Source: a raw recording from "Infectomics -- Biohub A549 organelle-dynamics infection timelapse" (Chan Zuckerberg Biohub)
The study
The archive films live human lung adenocarcinoma cells (A549) carrying fluorescent reporters, with or without flavivirus, pairing light-sheet fluorescence with label-free imaging to follow organelles during infection. With this marker there are 16 Zika fields (well B2) and 4 uninfected fields (well A2).

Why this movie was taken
It is one of the Zika fields (MOI 5), not chosen for what it shows; fields of one well may overlap. Left: fluorescence, green = SEC61B (endoplasmic reticulum), magenta = pAL17 (viral infection reporter). The archive labels the wells G3BP1; SEC61B is inferred from the plate name and signal pattern. From general knowledge, not the record, flavivirus sensors of this kind are anchored in the ER and move into the nucleus once cut by the viral protease. Right: label-free phase, one plane, same field. 67 frames, 30 min apart, 3 to 36 h after infection (taking the archive's 'hours post perturbation' as the first frame); 0.227 µm per pixel. The fluorescence is a projection that may not span the cells' depth, shown at gamma 0.7 and fixed contrast; bright parts can saturate. Bleaching, drift and focus are uncorrected.

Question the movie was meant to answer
Do the ER, the reporter's distribution and cell shape change over time after Zika virus is added, and if so, when and in which cells?

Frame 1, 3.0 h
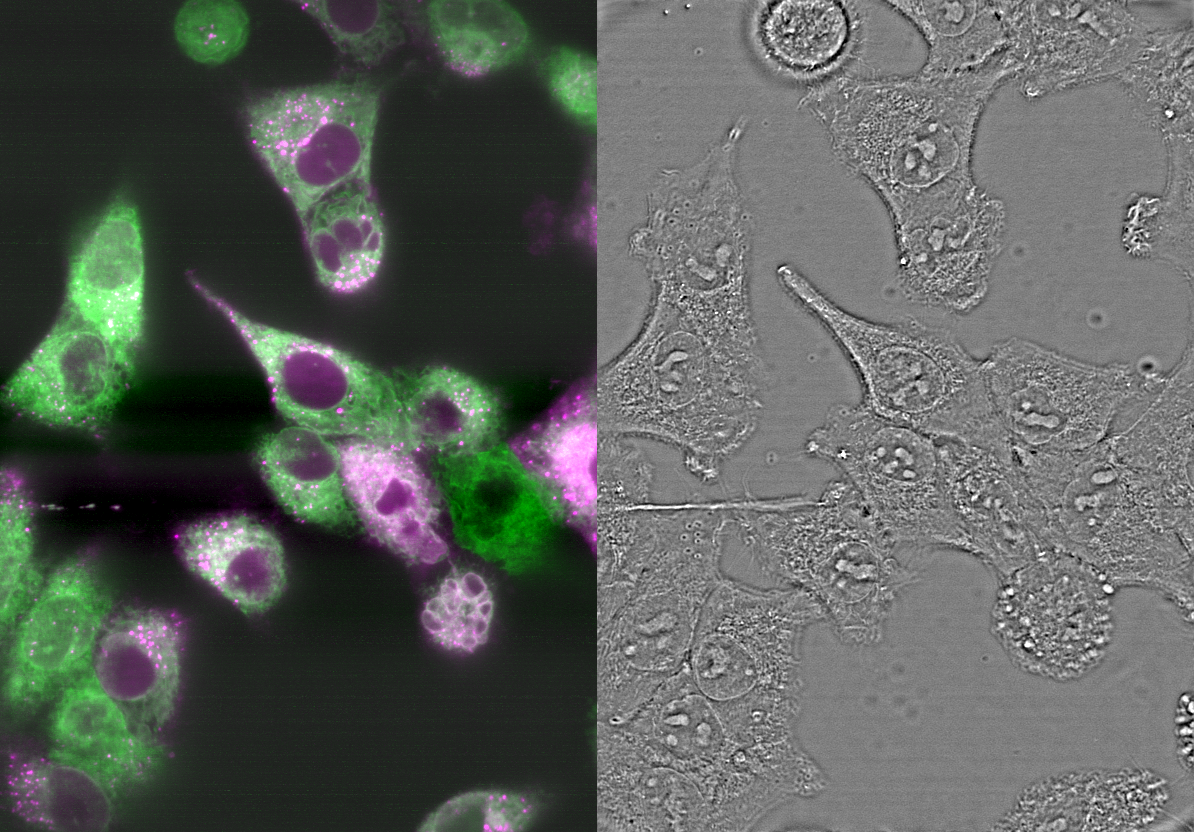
These A549 lung cells carry two reporters that share the ER. SEC61B, a translocon subunit, marks the network of tubules and sheets that runs from the nuclear envelope outward, where secretory and membrane proteins are made. Zika virus translates its polyprotein on this membrane and reshapes it into replication compartments. pAL17 is probably an ER-anchored sensor that viral NS2B-NS3 protease cuts, freeing a fragment to enter the nucleus. The movie asks whether, when and in which cells this happens, and what follows for the ER and cell shape.

At 3 h most cells are spread and attached, with clear nucleoli in phase and a lacy ER meeting a smooth nuclear rim. Expression of both reporters varies widely between neighbours. pAL17 lies in the ER and in bright cytoplasmic puncta, possibly lysosomes or aggregates, but several nuclei already hold a diffuse, dimmer signal. Little protease would be expected so early, so this is probably baseline leakage; infection should be judged by nuclear signal rising within a cell.

A few cells are already abnormal: two contain several SEC61B-rimmed compartments, probably nuclear fragments or micronuclei, though vacuoles are possible in the rounder, granular one. Another cell is rounded up, perhaps for mitosis. None of this can yet be attributed to virus.

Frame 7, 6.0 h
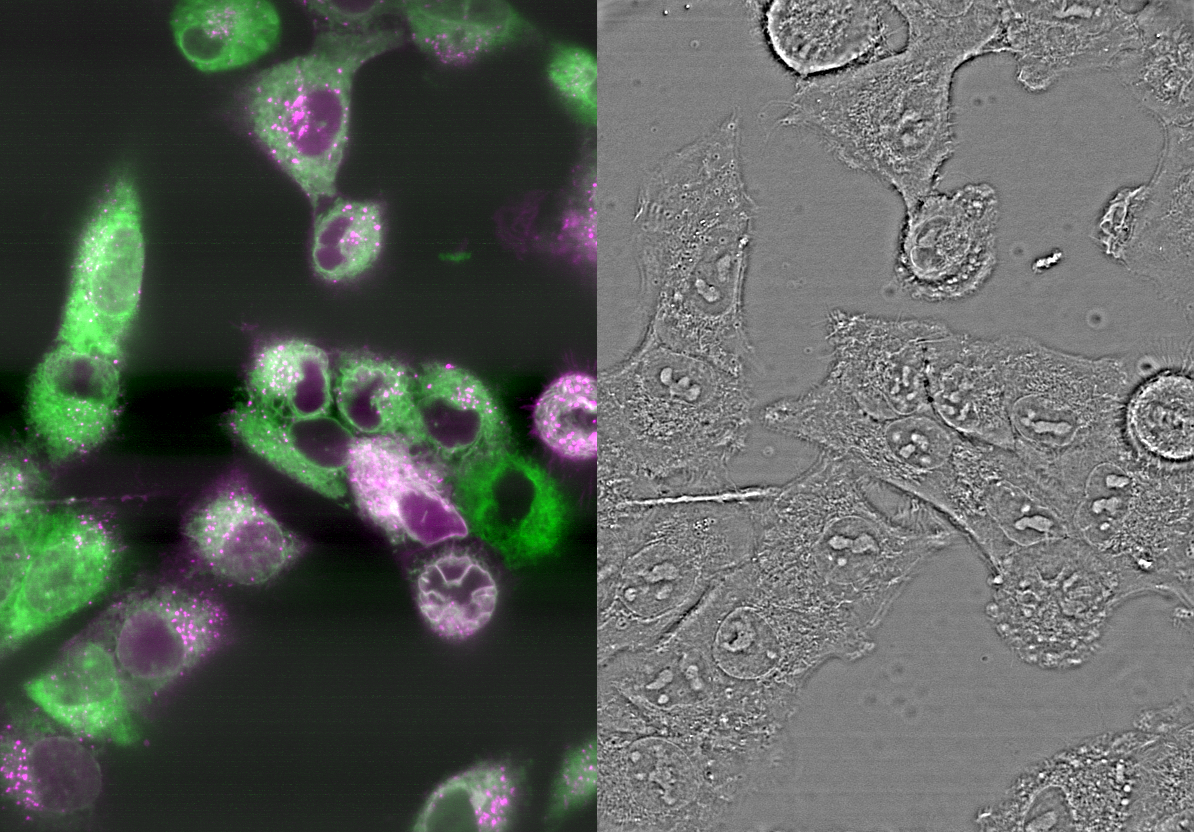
Cell division, not infection, drives the clearest change here. The tapered cell in the central cluster withdrew its long process and rounded up by 3.5 to 4 h. Its nuclear pAL17 signal disappeared as ER lined the cell periphery around a clear spindle and chromosome region. Two daughters were apart by 4.5 h and spread with nucleoli by 6 h. pAL17 fills their nuclei again from about 5 h, probably because the soluble fragment dispersed at envelope breakdown and was re-imported. Nuclear signal can therefore recover without new cleavage. The heavily labelled cell at the neighbouring edge has now rounded with a cleared centre, probably entering mitosis.

The rounded cell noted at 3 h has not divided and now shows a nucleus-like compartment, making ordinary mitosis unlikely. In the granular cell, SEC61B partitions have opened into incomplete septa, which favours a deeply lobed nucleus over separate vacuoles or micronuclei.

No interphase cell shows a convincing nuclear pAL17 rise.

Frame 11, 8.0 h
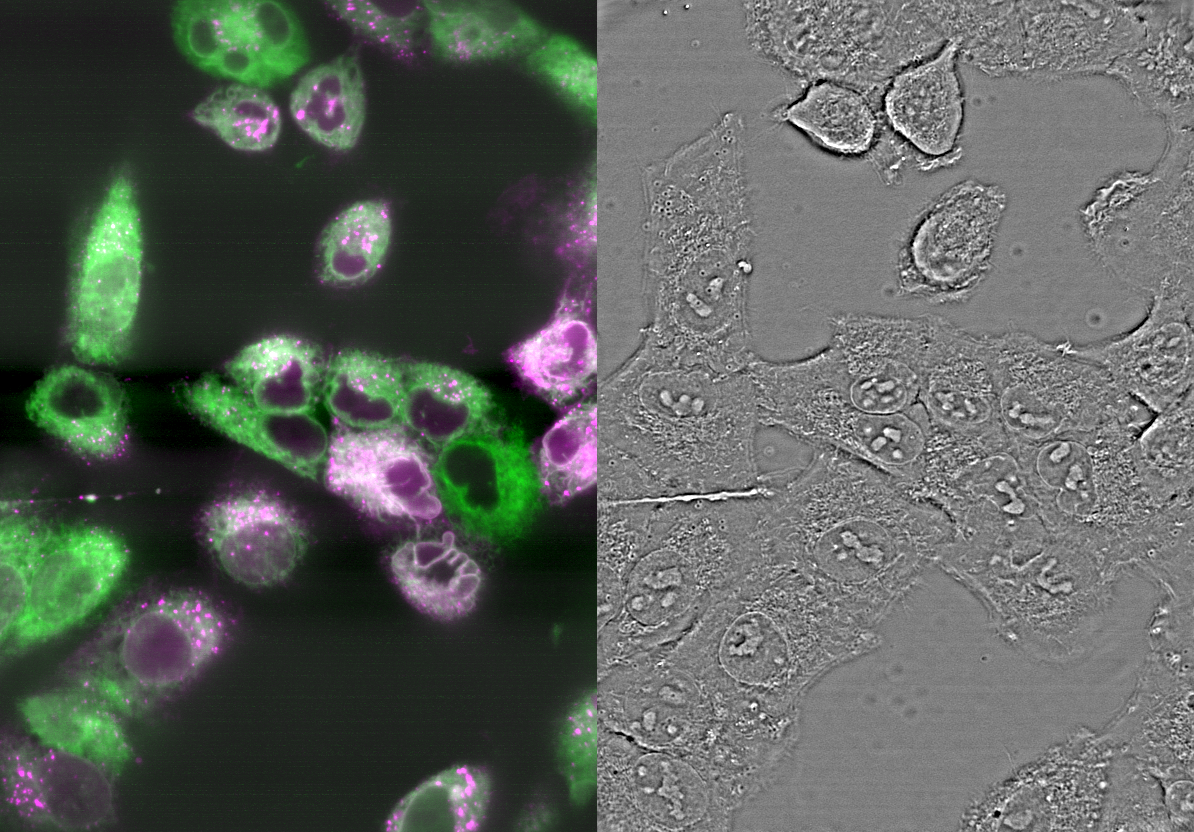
Cell division still dominates, so these A549 cells are cycling normally at 8 h. The heavily labelled edge cell did divide: its daughters are separate by 6.5 h, and by 8 h they have spread, with pAL17 back in their nuclei. The triangular cell above the small rounded one then detached from it, rounded by 7 h, elongated as if in anaphase at 7.5 h and was two daughters by 8 h. Its bright pAL17 puncta were shared between both, as expected of organelles or aggregates that persist through mitosis.

The round cell at the top edge flattened by 6.5 h without splitting and now holds several SEC61B-rimmed compartments. This suggests mitotic exit without cytokinesis, leaving a multinucleate or fragmented nucleus, though vacuoles are possible; if so, mitosis should not have been dismissed earlier.

Nuclear lobes shift in the strongly pAL17-positive cluster cell, and the folded nucleus beside it keeps its septa. No interphase nucleus clearly gains pAL17, and the ER stays reticular, so there is no visible sign of infection yet.

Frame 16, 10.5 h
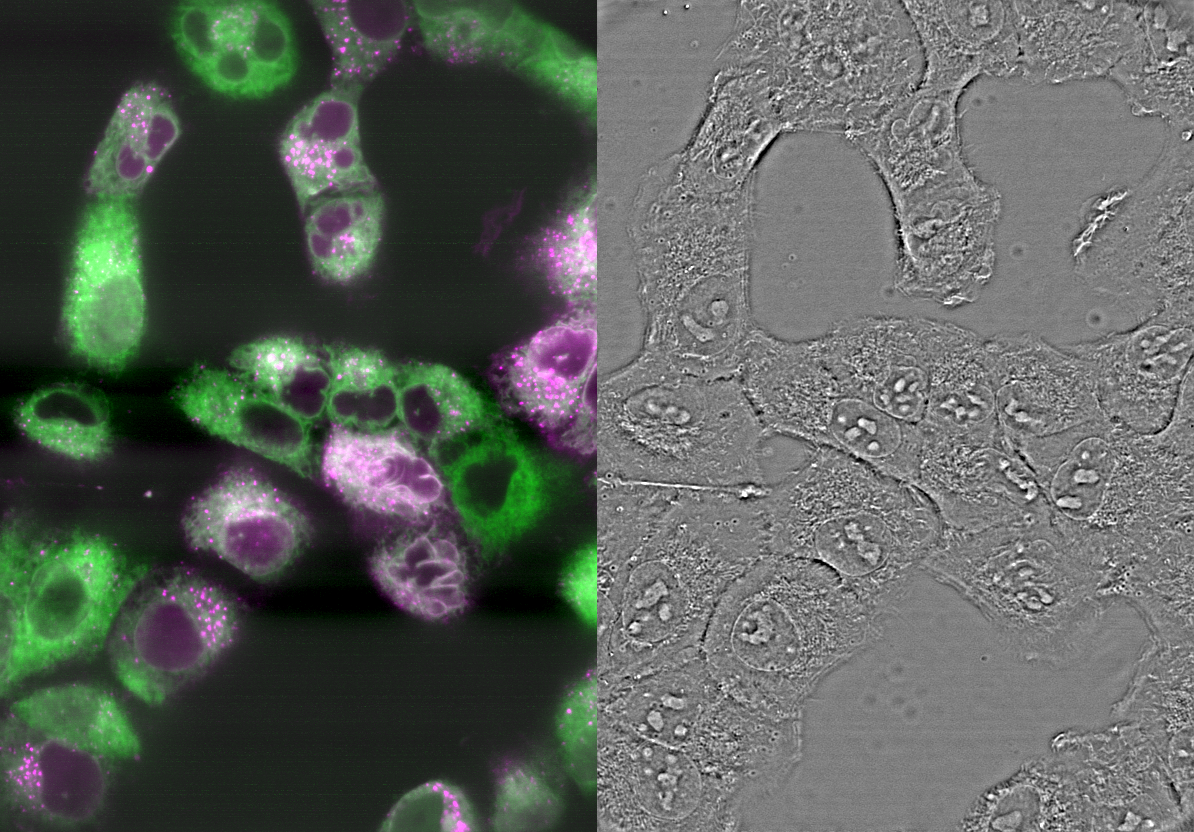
The newly divided cells are now re-spreading and migrating. One daughter crossed to the tall cell and touched it by about 10 h, while its sister stayed attached to the upper sheet and met the small, formerly isolated cell by 9 h. Each of the three contains two or more SEC61B-rimmed, pAL17-filled compartments. In the daughters these may be lobed nuclei or micronuclei from faulty chromosome segregation, although ordinary post-mitotic reshaping is possible; uninfected cells of this line also show divided or lobed nuclei.

The interphase cell below and left of the cluster is worth following as a candidate, but it does not yet report protease. Its nucleus, grey and barely distinct at 8 h, stands out by 10.5 h because the SEC61B signal over it falls by more than half, while its pAL17 does not increase. The ER has probably moved off the nucleus, or the imaged depth has changed.

In the strongly pAL17-positive cluster cell, the nuclear envelope folds into multiple septa, resembling its neighbour. This could reflect mechanical deformation or excess ER membrane; folded nuclei also occur without virus. Elsewhere the ER shows no clear reorganisation.

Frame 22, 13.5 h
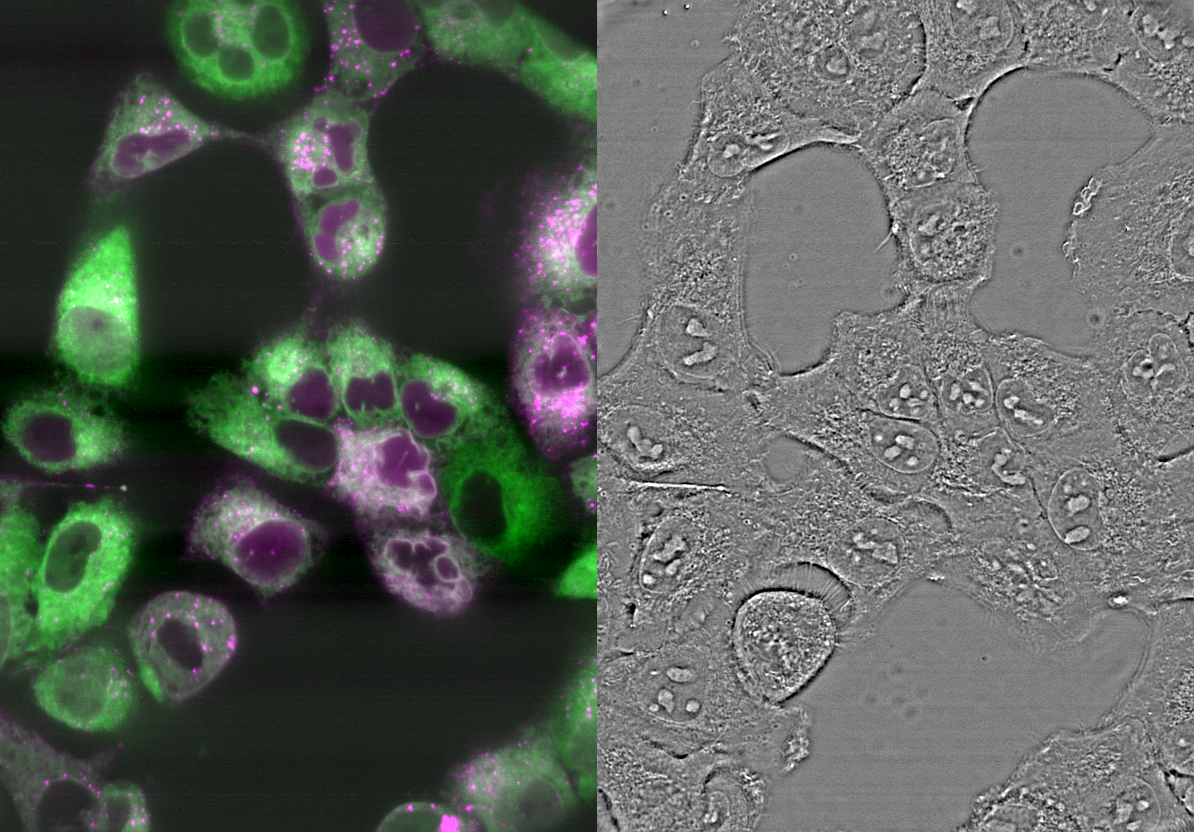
The cell rich in pAL17 puncta below the candidate cell probably entered mitosis: it stayed spread to 13 h, then by 13.5 h rounded up on retraction fibres that keep it tethered where it had been spread. Its nuclear pAL17 shrank to a dim, irregular centre, as expected if the envelope is opening, though virus-induced rounding is possible until it divides.

The candidate nucleus turned greyer at 11 h and looks distinct again by 12.5 h only because ER has cleared from over it; its nuclear pAL17 is at its lowest so far at 13 to 13.5 h. By contrast, the small cell at the left edge and the upper-left cluster cell slowly gain nuclear pAL17 from about 12 h, with little change in the SEC61B over their nuclei. Overlying ER therefore does not explain these gains, and early protease cleavage is plausible, though they are still small.

The septa in both folded nuclei opened into broad lobes, and the tall cell's neighbour merged its compartments into one elongated nucleus, favouring reversible envelope folding over micronuclei. That cell also extended a process across the gap, while the small lower cell joined the cluster. The ER remains largely reticular.

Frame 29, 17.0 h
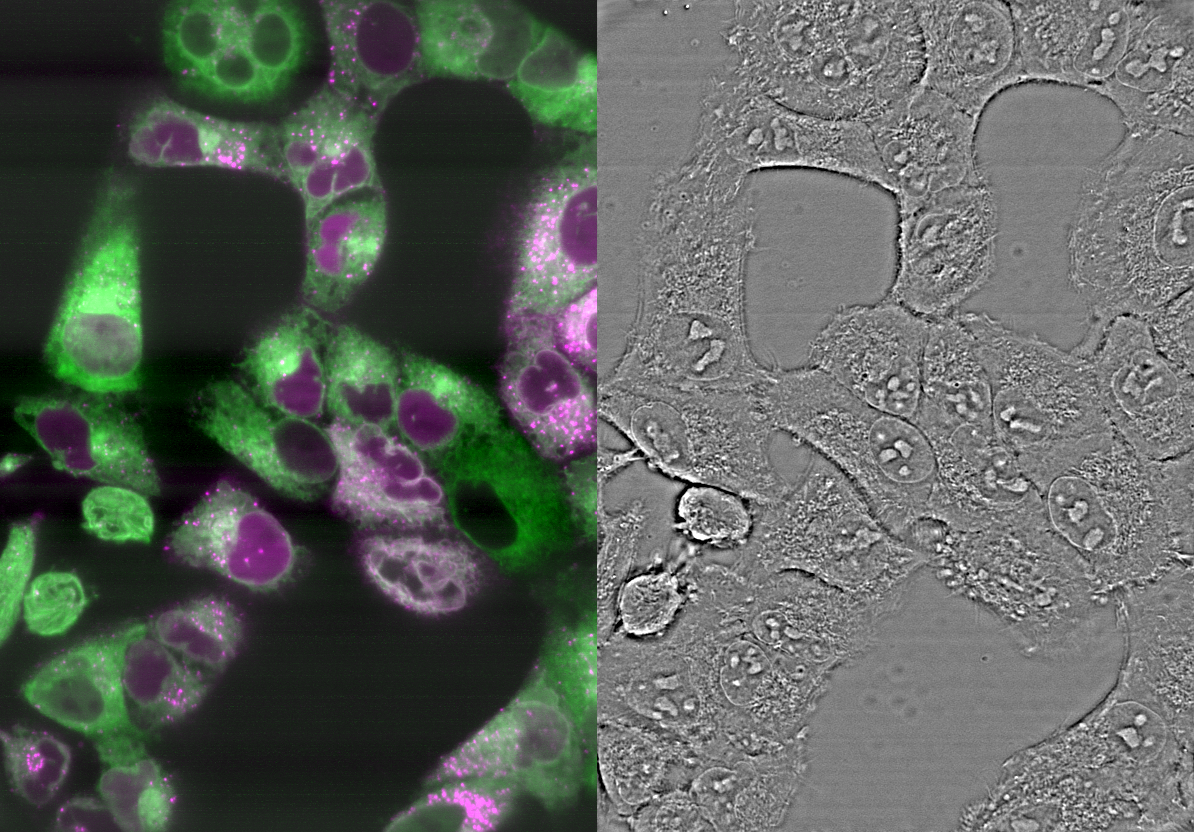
Nuclear pAL17 now climbs in several undivided cells, the first clear sign of protease activity, while uninfected-looking cycling continues beside them. The candidate nucleus holds about two and a half times the signal it had at 13.5 h, rising from about 14.5 h with little SEC61B over it. The right-hand cluster nucleus roughly doubles and the upper-left one also gains, with no matching change in overlying ER. In uninfected fields nuclear pAL17 stays flat or fades over this period.

Three cells divide. The puncta-rich cell's furrow was cutting by 14 h, and its two daughters later spread and regained nuclear pAL17. The SEC61B-rich cell beside it rounded at 14.5 h, with ER excluded from a central plate from 15 to 16.5 h, then formed two well-separated daughters by 17 h; that longer metaphase-like stage may reflect slow chromosome alignment. A corner cell rounded and split by 16.5 h.

In a few pAL17-positive cells, including the upper-left cluster cell and the small cell of the upper sheet, a compact SEC61B-bright patch sits against an indented nucleus. These could be early viral replication membranes, or dense ER near the centrosome; some were already present at 13.5 h.

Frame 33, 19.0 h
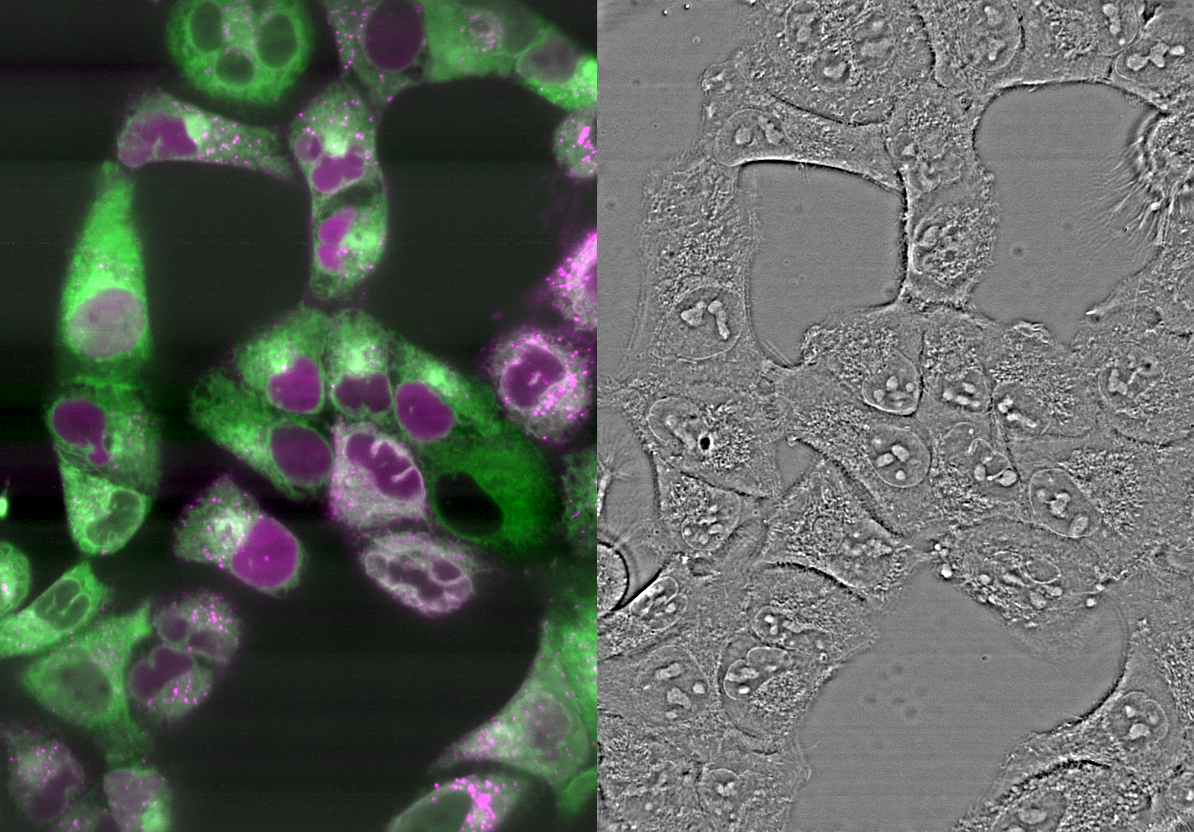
The accumulation of nuclear pAL17 is spreading through the cluster. The lower-left cluster nucleus roughly doubles between 17 and 19 h while the SEC61B over it changes little, so overlying ER cannot account for it; the upper-left cluster nucleus and the cell below the tall one also gain by half or more. The candidate keeps its pAL17-rich nucleus without dividing. Cleavage of the sensor in individual cells at different times fits this pattern.

The SEC61B-rich daughters complete mitotic exit. One is flattening by 17.5 h and the other by 18 h, and SEC61B again outlines their lobed nuclei. Those nuclei hold little pAL17, so dividing alone does not fill a nucleus with the reporter.

The puncta-rich cell at the open edge on the right begins to withdraw by 18 h and is rounded on long retraction fibres by 19 h. It probably is entering mitosis, but it lies partly outside the field, so virus-induced rounding remains possible.

The compact SEC61B patches mostly persist beside indented nuclei. The upper-left cluster cell's patch is more diffuse at 19 h, so at least this one is not a steadily growing compartment.

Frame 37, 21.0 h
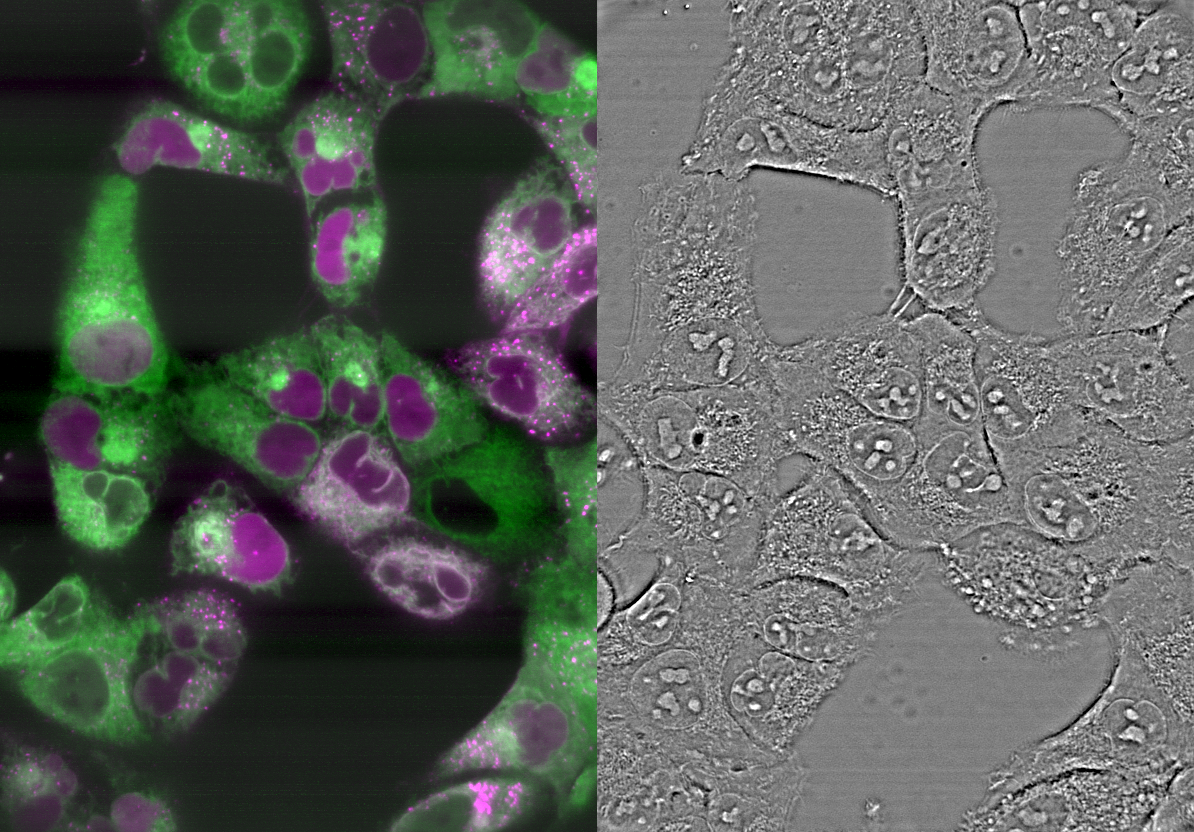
ER remodelling now becomes conspicuous. In the upper-left and upper-middle cluster cells, SEC61B draws together from broad perinuclear haze into small, bright bodies against the nucleus, the middle one by about 20 h and the left by 20.5 to 21 h. The left nucleus is already pAL17-rich, but the middle one is still dim, so the ER body does not simply follow visible nuclear reporter. A larger patch condenses against the indented nucleus of the cell below the tall cell, while the small cell of the upper sheet, with its crescent nucleus, has dense ER containing dark, vacuole-like holes.

The candidate's ER forms a ring beside its pAL17-rich nucleus although phase shows the cell still spread. In other Zika-infected human cells, ER is drawn into a ring-shaped compartment beside the nucleus with the centrosome in its core (PMC13517270), so viral and centrosomal readings need not exclude each other. Such compact bodies are rarer in the uninfected fields, though nothing here labels viral membrane.

The rounded right-edge cell had re-spread with pAL17-containing nuclear compartments by 19.5 h, consistent with mitotic exit, but its division was not captured. The folded-nucleus cell below the cluster withdraws its margin and turns granular; its nuclear envelope persists, so stress is possible.

